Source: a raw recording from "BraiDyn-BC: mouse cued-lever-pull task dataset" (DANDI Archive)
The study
An open collection linking wide-field calcium imaging of dorsal cortex to behaviour over 15 training sessions. Water-restricted, head-fixed mice learn to pull a lever with the right forelimb within 1 s of a tone and hold it for a water drop.

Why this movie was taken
One of many recordings, not chosen for its content. Awake female VG1-GC#122 (VGluT1-Cre::Ai162, 175 days), training day 15. GCaMP6s in excitatory neurons reports population calcium, not single cells, through intact skull. Olfactory bulbs top, visual cortex bottom, left hemisphere left. Left panel: blue-excited fluorescence, fixed contrast. Right: blue minus violet dF/F against each pixel's 25th percentile in the clip, -6.9% (black) to +32.7% (white); blood-flow signal may remain on vessels. 59.4 s excerpt, about 0.3 s per frame (9 raw frames averaged), blurring fast events; no spatial scale. Tone with successful pull 3.8 s; water 4.0 s. Lever bouts start 0.2, 3.8 (to 7.0), 8.6, 11.1, 14.4, 18.5, 21.8, 25.8, 28.9, 32.2, 35.2, 37.4, 40.9, 44.4, 45.7, 47.4 (to 50.4), 53.9, 58.0 s. Licks accompany most bouts, longest 3.9-9.5 s. Load-sensor movement is highest 48-52 s.

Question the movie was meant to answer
Does cortical activity change around the tone, pulls, licking and body movement, and if so where and when?

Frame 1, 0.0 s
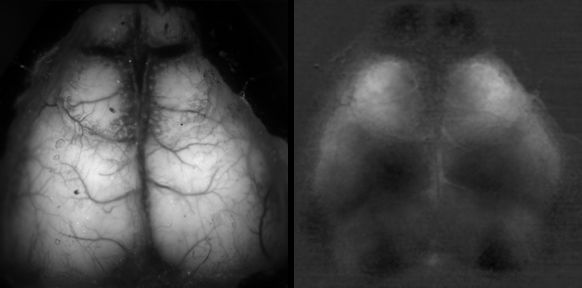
We are looking at the excitatory network of the mouse dorsal cortex. Glutamatergic neurons carry GCaMP6s, which brightens when spiking lets calcium in, so each patch sums many cell bodies and their neuropil. Frontal motor areas plan and drive forelimb and tongue movements, the somatosensory cortex behind and lateral to them receives touch and limb feedback, retrosplenial cortex flanks the midline, and visual cortex lies at the back. Callosal fibres and shared inputs couple the hemispheres. Fifteen days of training should have linked the tone to a right forelimb pull, controlled mainly by left motor cortex, followed by licking for water. The recording can test whether these events engage local areas or the whole sheet.

The cortex is already active before the tone. Frontal and anterolateral cortex is raised on both sides, with a weaker band running back along the lateral margins, while central, probably limb and trunk sensorimotor, territory and patches of visual cortex sit low. A lever bout starts at 0.2 s, within this averaged frame, but GCaMP6s rises and decays slowly, so the signal probably also carries earlier activity. Its near symmetry suits licking, orofacial movement or arousal better than a right forelimb command alone. Thin bright lines along the midline sinus and its branches are probably residual blood-flow signal.

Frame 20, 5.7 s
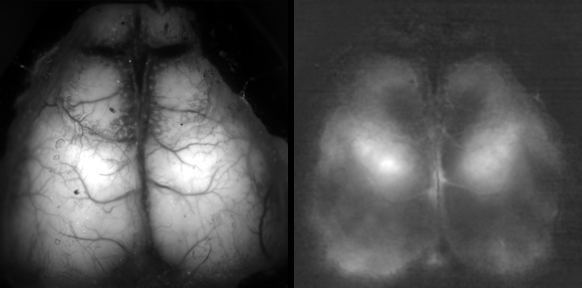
The cortex has already entered a distinct state when the tone sounds; the pull and reward are then followed by an ordered, bilateral sensorimotor response. After the 0.2 s bout, frontal activity fades to near reference by 1.2 s, which suits a leftover from earlier. Limb and anterolateral somatosensory cortex, however, climb out of their trough within about 0.6 s, so the bout and its licks probably recruit them. Most cortex is quiet by about 2 s.

Medial frontal cortex and lateral somatosensory cortex, probably whisker territory, rise weakly together at 2.7 s. From 3.3 s the medial frontal and retrosplenial areas stand above sinking limb cortex, and at 3.6 s the retrosplenial strip is clearly raised with limb cortex at its floor. The tone comes only at 3.8 s, so it cannot have started this midline state; preparation or an internal state is more likely. Retrosplenial cortex peaks at 3.9 s, frontal-lateral and limb cortex join at 4.2 s, and frontal cortex peaks near 4.5 s. By 5.7 s it has eased, but limb sensorimotor cortex has grown to about 30% above baseline on the left and 20% on the right, and raw fluorescence brightens there too.

The lever is still held and the mouse is licking, so limb feedback, posture and ongoing motor output probably sustain this activity. The stronger left focus fits a right forelimb contribution, but the large right response suggests whole-body engagement. Slow GCaMP6s decay also lets calcium signal accumulate.

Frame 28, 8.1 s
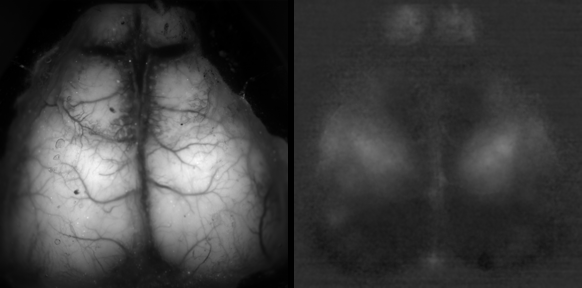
The task response is winding down, even though the mouse keeps licking. Central sensorimotor cortex holds its peak until about 6.0 s, then has clearly dimmed by 6.6 s, before the lever bout ends at 7.0 s. Its excitatory drive therefore probably weakened during the hold, and slow GCaMP6s decay stretches out the remaining fall. The earlier idea that holding and licking sustain this activity now needs limiting: neither keeps it at peak.

Frontal cortex fades too, and visual cortex drops to near or below its reference level by 8.1 s. The left limb focus loses its lead by 7.8 s, leaving the right as strong or slightly stronger. This fits waning right-forelimb drive on top of a bilateral signal from posture or other movement.

The olfactory bulbs go the other way, brightening together from 6.6 s and staying raised as the cortex quiets. Mitral and tufted cells express VGluT1, so changed sniffing or breathing may be driving them, though neither was reported and residual blood-flow signal could contribute.

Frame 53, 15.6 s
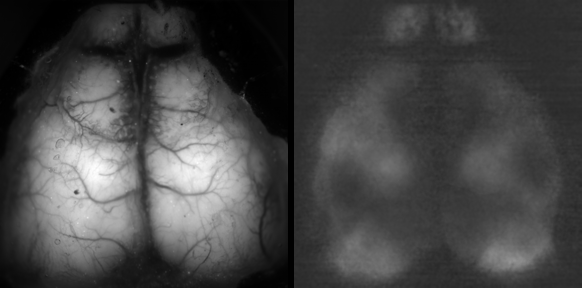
The cortex now moves through states without any new tone, so both its body-movement and midline patterns can arise outside the cued trial. Around the 8.6 s bout, limb cortex strengthens modestly on both sides and then eases by 9.6 s. Lateral frontal, somatosensory and limb cortex climb again from 10.2 s, before the 11.1 s bout, and limb cortex peaks with it. By 12.0 s activity is broad, reaching lateral somatosensory and visual cortex. Limb feedback, orofacial movement and arousal probably recruit these areas together, though dark veins show some remaining blood-flow signal.

By 13.2 s sensorimotor activity has collapsed while visual patches persist, so visual cortex is not simply following movement drive. At 13.8 s retrosplenial and medial frontal cortex rise, and by 14.1 s limb and lateral areas have sunk into deep troughs, all before the 14.4 s bout. Frontal, limb and lateral cortex then return together by 15.0 s, and by 15.6 s the midline has faded and compact limb activity remains. This repeats the order around the cued pull, where the midline state also came before the tone, favouring an internal or movement-preparatory state over a tone-specific response.

The olfactory bulbs peak at about 12.3 s, late in the broad state, dip around the 14.4 s bout and recover by 15.6 s, so their earlier opposition to cortex was not a fixed relationship.

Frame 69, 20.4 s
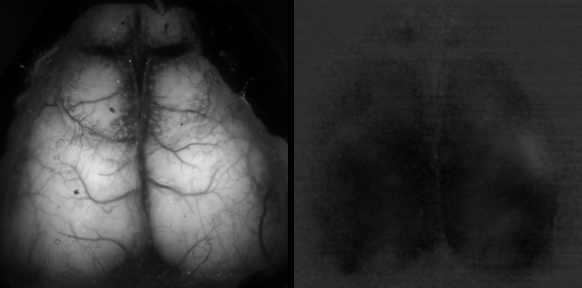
The cortex runs through its midline-then-sensorimotor sequence again, with the midline state once more ahead of the lever. Limb activity fades by 17.1 s, while visual cortex and left lateral somatosensory cortex, probably whisker territory, stay active. By 17.7 s the left lateral activity condenses to a focus, paired with a small focus in left medial frontal cortex. At 18.0 s, before the 18.5 s bout, medial frontal cortex rises on both sides with retrosplenial cortex, and both limb areas sink, the right more deeply. Visual cortex and the olfactory bulbs also weaken. This supports the preparatory or internal-state reading, since no tone or new lever bout has begun.

After the bout starts, frontal-lateral cortex returns by 18.9 s, then joins limb sensorimotor cortex on both sides by 19.5 s. The sharp midline streak at 18.6-18.9 s follows the sinus and its branches, so it is probably blood-flow or motion signal rather than retrosplenial firing.

By 20.4 s nearly the whole sheet has dropped below reference, sparing only a fading remnant in right anterolateral sensorimotor cortex. Shared excitatory drive has probably been withdrawn, though an uncorrected blood-volume change could deepen the fall.

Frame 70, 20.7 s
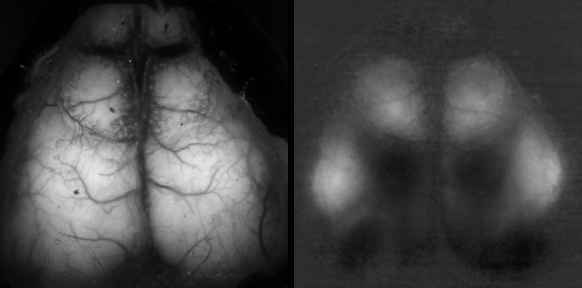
Excitatory drive returns abruptly to two separate territories, frontal motor cortex and lateral somatosensory cortex, in both hemispheres. Both go from near or below reference to strongly raised within one frame, while the limb sensorimotor areas between them stay in a trough and visual cortex remains low. Such a rapid, matched rise suggests synchronous firing, and it is too fast to be mainly a blood-volume change.

The lateral foci probably lie in whisker cortex, and the frontal signal is strongest in its medial-posterior part, where whisker motor cortex lies. In mice this frontal region is strongly innervated by whisker somatosensory cortex (PMC5798595), and callosal fibres join the two sides, so a whisking or touch event could recruit this pattern. Whisking was not reported, and orofacial movement or a spontaneous cortical burst after the quiet spell could do the same. The faint right lateral patch at 20.4 s lay in front of the new focus and was fading, so it was left over from the previous state rather than the burst's first sign.

The next lever bout starts only at 21.8 s, and retrosplenial cortex stays quiet, so this differs from the earlier midline-first sequence and shows that frontal cortex can activate without limb cortex.

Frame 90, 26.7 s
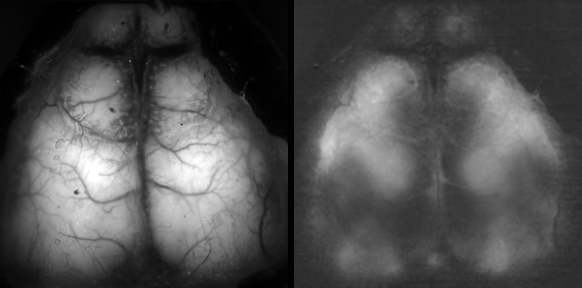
The frontal-whisker burst grows for one more frame, with whisker cortex reaching nearly 25% above baseline at 21.0 s, and is gone within about a second: by 21.6 s both territories have lost most of their signal. Limb, anterolateral and visual cortex and the olfactory bulbs lie in deep troughs, leaving medial frontal and retrosplenial cortex faintly raised, so the burst passes into a weak midline state just before the 21.8 s bout. By 22.8 s frontal-lateral and limb cortex have returned with the bulbs, a weak version of the earlier sequence.

The next bout begins differently. Limb cortex keeps small bilateral foci at 24.6 s and strengthens from 24.9 s, almost 1 s before the 25.8 s bout, while frontal cortex stays near reference and right visual cortex sits in a trough. The bright sinus at bout onset is probably blood-flow or motion signal. By 26.7 s anterolateral frontal and probable orofacial cortex have risen strongly, joined by visual cortex and the bulbs. Limb or postural activity probably came first, followed by licking-related drive, so the recruitment order is not fixed. Whisker cortex, prominent in the burst, stays comparatively low, suggesting that the burst and this bout engage different networks.

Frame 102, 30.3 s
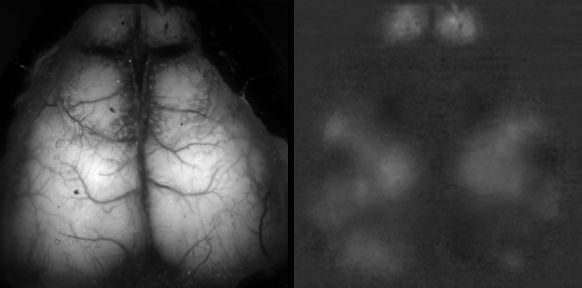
The cortex hands over from a frontal-orofacial state to a sensory one, and the next lever bout recruits little frontal cortex. Anterolateral frontal cortex declines steadily from its 26.7 s peak, to about a third by 27.9 s, while limb and orofacial activity fades more slowly and whisker cortex sits near reference. By 28.5 s, before the 28.9 s bout, left lateral somatosensory cortex, probably whisker territory, is strongly raised, the right only weakly; visual cortex is raised on both sides, and the olfactory bulbs are at their brightest by 28.8 s. A bout of sniffing and whisking, which often go together in mice, or a rise in arousal could explain this, but neither was reported.

Around the bout, limb and anterolateral somatosensory cortex strengthen, peaking near 29.4 s, then shrink to bilateral limb foci by 30.3 s, with frontal cortex near or below reference. Limb feedback or posture fits better than strong motor-cortical drive. No retrosplenial rise is evident at 28.5 s, so the midline-first pattern is not required before a bout. The sinus flips from dark at 28.5 s to bright around bout onset, supporting a blood-flow or motion origin.

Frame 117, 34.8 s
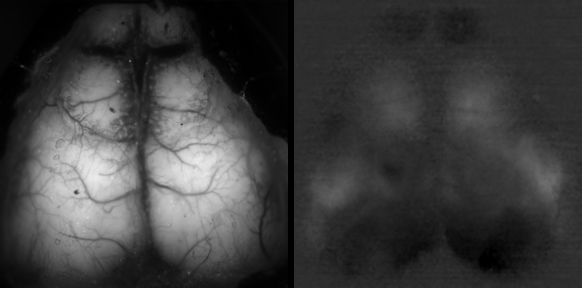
The cortex cycles between a frontal-whisker state and a limb-visual state, with the 32.2 s bout between them. At 31.2 s the limb foci and bulb activity have gone, while frontal cortex and probable whisker cortex are raised, more strongly on the left. They fade by 31.8 s. Just after bout onset, at 32.4 s, frontal, limb and lateral somatosensory cortex rise together, so whisker cortex is not excluded from bouts as the 26.7 s note suggested. By 33.3 s activity has narrowed to sharp bilateral limb foci and visual patches, with frontal and whisker cortex low, which fits limb or postural feedback outlasting motor drive.

By 34.2 s most of the sheet is below reference, deepest laterally, leaving only faint rings in limb cortex. At 34.8 s frontal and whisker cortex rebound on both sides while visual cortex and the bulbs stay low. This repeats the trough-then-burst seen at 20.4-20.7 s, favouring a recurrent network state, perhaps linked to whisking. Each such episode precedes a bout by about a second or less, but bouts are frequent enough for coincidence.

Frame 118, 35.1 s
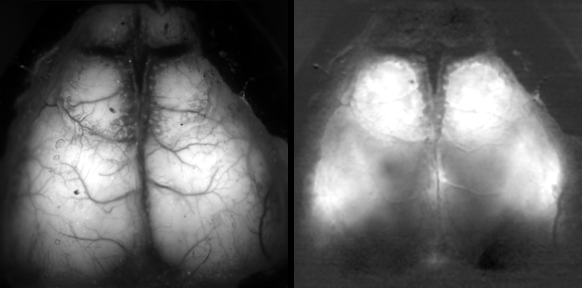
The rebound that began at 34.8 s becomes a near-synchronous burst of excitatory activity in frontal motor and lateral somatosensory cortex of both hemispheres. Within one frame both territories go from faintly raised to near or at the display ceiling, so the true frontal peak may be higher. So 34.8 s was the leading edge of the burst.

The bout at 35.2 s probably falls within this averaged frame, but the rise began before it, so feedback from the pull itself is unlikely to have started it, though a movement too small to register on the lever could have. The matched frontal and probable whisker foci repeat the 20.7 s pattern, and whisking, orofacial movement or a rebound from the quiet spell could drive them through sensorimotor and callosal connections. A right forelimb command alone would not explain such symmetry.

Limb cortex rises only moderately, perhaps partly through scattered light. Visual cortex stays low and the olfactory bulbs only recover towards reference, so this is not whole-sheet arousal. The bright sinus and its right branch probably carry residual blood-flow or motion signal.

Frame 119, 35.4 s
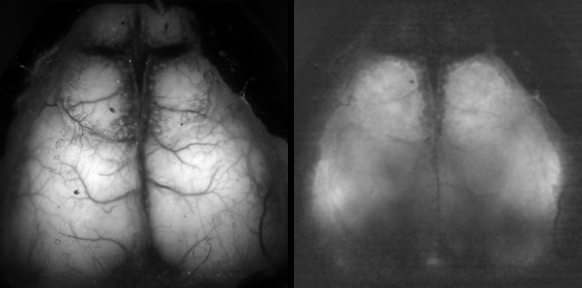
The frontal-whisker burst is already ending, and so is the pull, which lasted only from 35.2 to 35.4 s; synchronous firing was probably confined to a few tenths of a second. Frontal motor cortex drops by at least 40% on both sides within one frame, from the display ceiling to a moderate level, and raw fluorescence dims there too. GCaMP6s clears slowly, so so large a fall suggests that most of the drive stopped during the previous frame. Because the pull is over too, this frame cannot tell whether frontal cortex was helping to sustain it.

Lateral somatosensory cortex, probably whisker territory, fades somewhat less, by about 30%, and keeps bilateral foci. Touch or whisker feedback may be outlasting the motor-cortical volley, or calcium there may simply clear more slowly. Limb cortex falls by a similar fraction, as expected if much of its signal was light scattered from its neighbours, so it shows no sign of being recruited in its own right. Visual cortex recovers to slightly above reference.

The sinus and its right branch flip from bright to dark, so blood-flow or motion signal may exaggerate the size of the drop.

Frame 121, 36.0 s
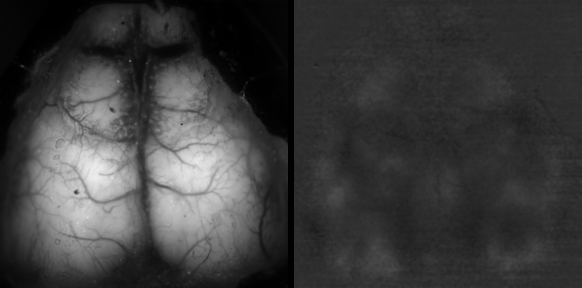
The burst collapses across the sheet, and the brief pull of 35.2-35.4 s leaves no sustained cortical response. At 35.7 s frontal motor cortex has roughly halved and whisker cortex has weakened to small lateral foci, while limb cortex holds enough signal to nearly match the frontal level and visual patches emerge on both sides. This brief levelling hints at a shift toward limb and visual areas, as after the 32.2 s bout, but by 36.0 s limb cortex has fallen too, so limb recruitment never develops. A pull of only about 0.2 s gives little feedback, and posture may have been left unchanged.

Most cortex is now near or slightly below reference, with faint remnants in frontal, left whisker and visual cortex. Raw fluorescence dims as well. So fast a fall is steep for GCaMP6s decay alone; a blood-volume rise following the burst, incompletely corrected, probably deepens it. The bulbs stay near reference, giving no sign of renewed drive there.

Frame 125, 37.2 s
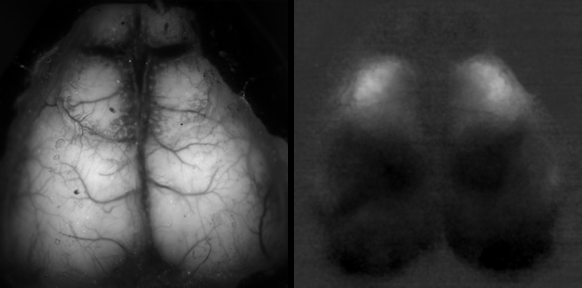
Excitatory drive withdraws from most of the sheet, then returns selectively to frontal motor cortex in both hemispheres. Faint limb foci are almost all that remains at 36.3 s. By 36.6 s lateral somatosensory cortex, including probable whisker territory, is in a deep trough. Frontal cortex shared the strongest part of the burst but dips less, so post-burst blood volume alone does not explain this pattern; active inhibition or loss of thalamic drive may contribute.

At 36.9 s matched anterolateral frontal foci emerge while limb and lateral somatosensory cortex stay at the display floor. By 37.2 s the foci have strengthened and spread backward, somatosensory cortex has partly recovered, and visual cortex has sunk in turn. The rise precedes a momentary lever contact at 37.4 s by about half a second, so preparation for a small forelimb movement is plausible; no lick accompanied this contact, which makes a licking command less likely. A spontaneous rebound is the alternative.

The trough-then-frontal sequence recurs, but with anterolateral frontal cortex leading. Whisker cortex is only climbing back out of its trough, fastest in a faint right lateral patch.

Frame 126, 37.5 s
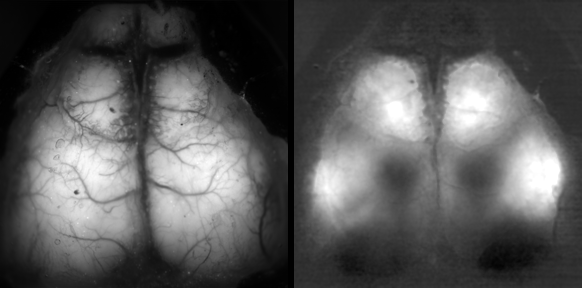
Frontal motor and lateral somatosensory cortex burst together again in both hemispheres, a repeat of the 20.7 and 35.1 s pattern that is stronger than the first and somewhat smaller than the second. Lateral cortex goes from near or below reference to the display ceiling within one frame, more extensively on the right, where a faint patch was already emerging at 37.2 s.

The frontal peak also moves, from anterolateral cortex to a more medial and posterior focus on each side. Whisker motor cortex lies medially in mice and receives strong input from whisker somatosensory cortex (PMC5798595), so a whisking or face-movement loop is plausible, perhaps following a preparatory lead in anterolateral cortex. Whisking itself was not reported, and no lick contact was recorded here.

The lever registered only a momentary contact at 37.4 s, and the frontal rise preceded it. Limb cortex climbs out of its trough to only about 6% above reference, partly perhaps through scattered light, and visual cortex stays low, so neither limb feedback nor whole-sheet arousal explains the burst.

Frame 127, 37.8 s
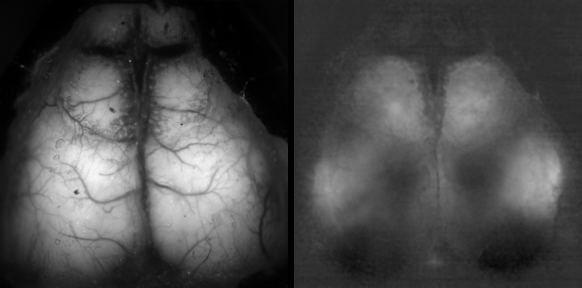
The frontal-whisker burst shuts off as quickly as the one at 35.1 s, so this also looks like a brief synchronous volley rather than sustained drive to the lever. Within one frame frontal motor cortex falls from the display ceiling to roughly half on both sides, keeping mainly its medial-posterior foci. GCaMP6s clears slowly, so most firing had probably stopped during the previous frame. The sinus stays dark throughout, unlike its flip at 35.4 s, so a vessel or motion artefact is a weaker explanation for this drop.

Lateral somatosensory cortex, probably whisker territory, dims too but remains the most active area, especially on the right. Whisker touch or movement feedback may outlast the motor volley, and a stronger left-sided input could explain the asymmetry.

Limb cortex slips to a few per cent above reference as its neighbours fade, which fits scattered light having lifted it at 37.5 s. Visual cortex remains suppressed. The lever contact at 37.4 s was momentary and is already over, and no limb response of its own has followed it.

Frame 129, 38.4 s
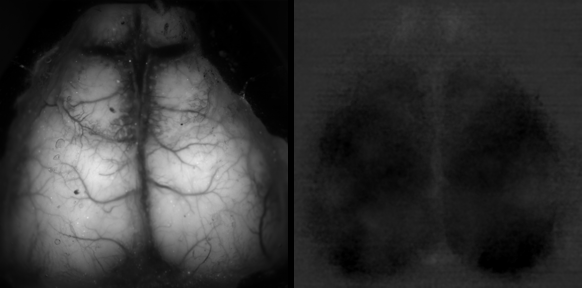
The burst gives way to a sheet-wide withdrawal of excitatory drive. By 38.1 s frontal motor cortex and lateral somatosensory cortex, probably whisker territory, are only faintly raised, with the right lateral focus outlasting the left. By 38.4 s almost the whole cortex lies below reference, though the lever bout began only 1 s earlier. Limb cortex sinks without ever being engaged, so this bout leaves even less limb response than the last.

The trough is deepest in anterolateral and limb cortex and right visual cortex, while the former frontal and whisker foci are shallower. Residual calcium may be holding those up, but local post-burst blood volume alone would not favour this pattern; lost thalamic drive or active inhibition is plausible, with a wider blood-volume change deepening it. Visual cortex, unlike after the 35.1 s burst, shows no rebound.

Troughs at 34.2, 36.6 and now 38.4 s bracket two bursts, suggesting a network alternating roughly every 2 s. The olfactory bulbs edge above reference, so they do not share the withdrawal.

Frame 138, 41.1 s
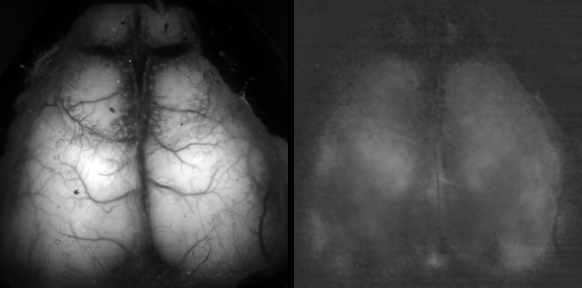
The cortex leaves the trough through the midline-then-sensorimotor sequence rather than another frontal-whisker burst. Anterolateral and lateral somatosensory cortex sink further, deepest at 39.0-39.3 s, and only partly recover by 39.6 s, so the roughly 2 s alternation proposed earlier does not hold. Meanwhile right visual and adjoining posterior cortex rises, while left visual cortex stays low; lateralised visual input or a spontaneous state could cause this. Small paired foci, probably hindlimb or trunk cortex, persist within the trough.

At 39.9-40.2 s, before the 40.9 s bout, retrosplenial and medial frontal cortex rise with a left lateral focus, probably whisker cortex, much as at 18.0 s. This suits the preparatory or internal-state reading, but the state fades into another lateral and limb trough at 40.5 s, so it does not lead straight into the pull. By 40.8 s cortex is recovering and a sharp sinus signal appears that is probably vascular or motion-related.

At 41.1 s, around the end of the short bout, frontal and limb cortex return on both sides. The left limb focus leads and brightens in raw fluorescence, fitting right-forelimb drive or feedback. The bulbs are slightly raised at 39.0 s and slightly low at 40.5 s, a small change roughly opposite to the cortex.

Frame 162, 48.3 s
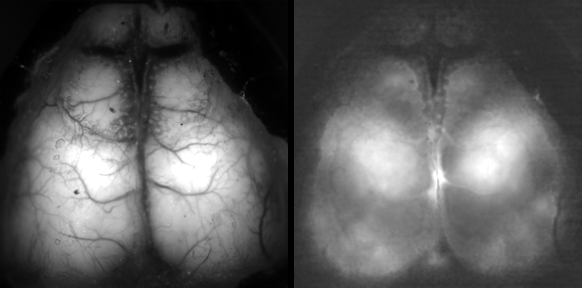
The brief bouts engage mainly left limb cortex, whereas the held bout at 47.4 s, with strong body movement, recruits limb cortex on both sides. After the 40.9 s bout left limb cortex climbs to about 22% above baseline by 42.0 s, against 12-15% on the right, then sharpens into a compact focus, probably forelimb. That focus lingers at 43.5 s while most other cortex falls to reference or below. At 43.8-44.1 s medial frontal and retrosplenial cortex rise faintly over a low right hemisphere, so a weak midline state again precedes a bout. The left limb focus jumps within the frame of the 44.4 s bout, peaks about 0.3 s later and is still as high at 45.9 s; the momentary contact at 45.7 s adds no separate response. This fits right-forelimb drive or feedback, perhaps held by posture.

At 47.1 s the cortex is in another trough with a few small lateral foci, and retrosplenial cortex is below reference, so no midline state precedes the 47.4 s bout.

At 48.3 s both limb territories are strongly raised, the right at least matching the left, and raw fluorescence brightens there too. Load-sensor movement is high from 48 s, so limb and trunk feedback plus postural drive probably dominate over the pull itself. Frontal and visual cortex rise less. Movement may exaggerate the response, since the sinus also flares.

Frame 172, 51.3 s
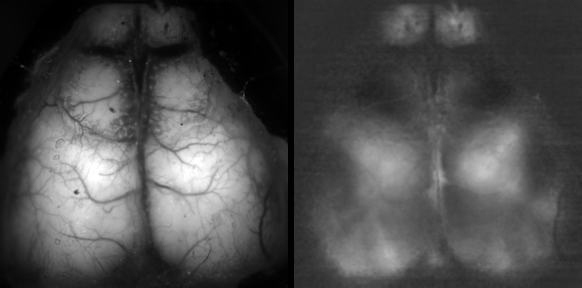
Limb sensorimotor cortex now stays active for about 3 s, much longer than the transient responses to earlier bouts. Both sides remain strongly raised through 50.7 s, with the left partly recovering at 49.5-49.8 s, so this is more than GCaMP6s decaying from one early volley. They are dimmer but still clearly raised at 51.3 s, after the lever bout ended at 50.4 s, while load-sensor movement is still high. Ongoing trunk and limb feedback or postural drive therefore fits better than the lever hold, which did not keep this cortex at peak in the cued trial. The sinus signal flickers from frame to frame while limb cortex changes smoothly, so movement artefact alone is a poor explanation, although one flare at 49.5 s does coincide with the limb recovery.

Frontal cortex disengages early: its signal shrinks by 49.2 s to a weak medial remnant, and anterolateral areas sink below reference. Strong frontal activity is thus not needed throughout the movement. The olfactory bulbs switch on by 48.9 s and stay raised, perhaps through faster breathing or sniffing, while visual cortex remains moderately active, more on the left, consistent with movement-related arousal.

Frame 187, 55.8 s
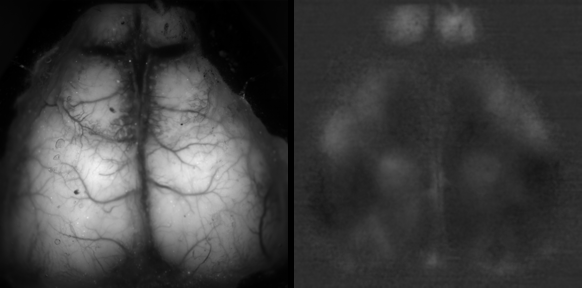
The sustained limb response ends about when body movement subsides. Both limb territories are still strong at 52.2 s, nearly 2 s after lever release, then fall sharply by 52.8 s, just after the high load-sensor period. This strengthens the case for trunk and limb feedback or postural drive over the lever hold. Visual cortex stays raised through 53.4 s, so it again outlasts movement drive, while left lateral somatosensory cortex sinks and the olfactory bulbs return to reference.

The 53.9 s bout then engages a different network. By 54.3 s frontal, lateral somatosensory, limb and visual cortex are all raised, with no clear midline rise at 53.4 s. By 55.2 s this has resolved into anterolateral bands, probably orofacial cortex, plus compact paired limb foci, fitting licking with limited limb feedback. Excitatory drive has largely withdrawn by 55.8 s, leaving weak remnants of both, while the bulbs remain raised, perhaps through sniffing.

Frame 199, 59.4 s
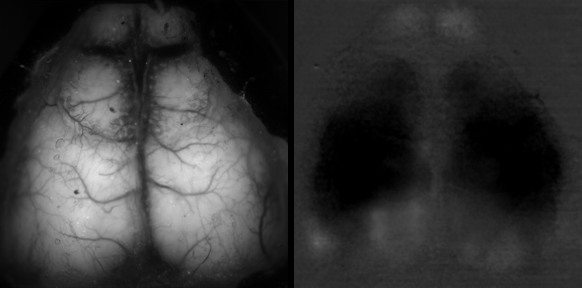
The cortex passes from trough through a frontal-whisker pattern and a midline state to a bout, then into another deep withdrawal. After the low at 56.4 s, medial frontal and lateral somatosensory cortex, probably whisker territory, rise together at 57.0 s, more weakly than in the earlier bursts. At 57.3 s retrosplenial cortex joins medial frontal cortex, and limb areas are low through 57.6 s, again before a bout (58.0 s) and without a tone. The same order, frontal-whisker then midline, appeared before the cued pull and after the 20.7 s burst, so the two patterns may be stages of one internal or preparatory sequence.

By 58.2 s frontal and limb cortex are raised on both sides, the right limb slightly more, and by 58.8 s little remains except a right limb focus, which suits posture or left-limb feedback better than right-forelimb drive.

At 59.4 s limb and lateral somatosensory cortex reach the display floor, with frontal cortex less suppressed. Retrosplenial and visual cortex and the bulbs stay near or above reference, so the withdrawal is regional. Lost thalamic drive or active inhibition is plausible, probably deepened by blood volume.

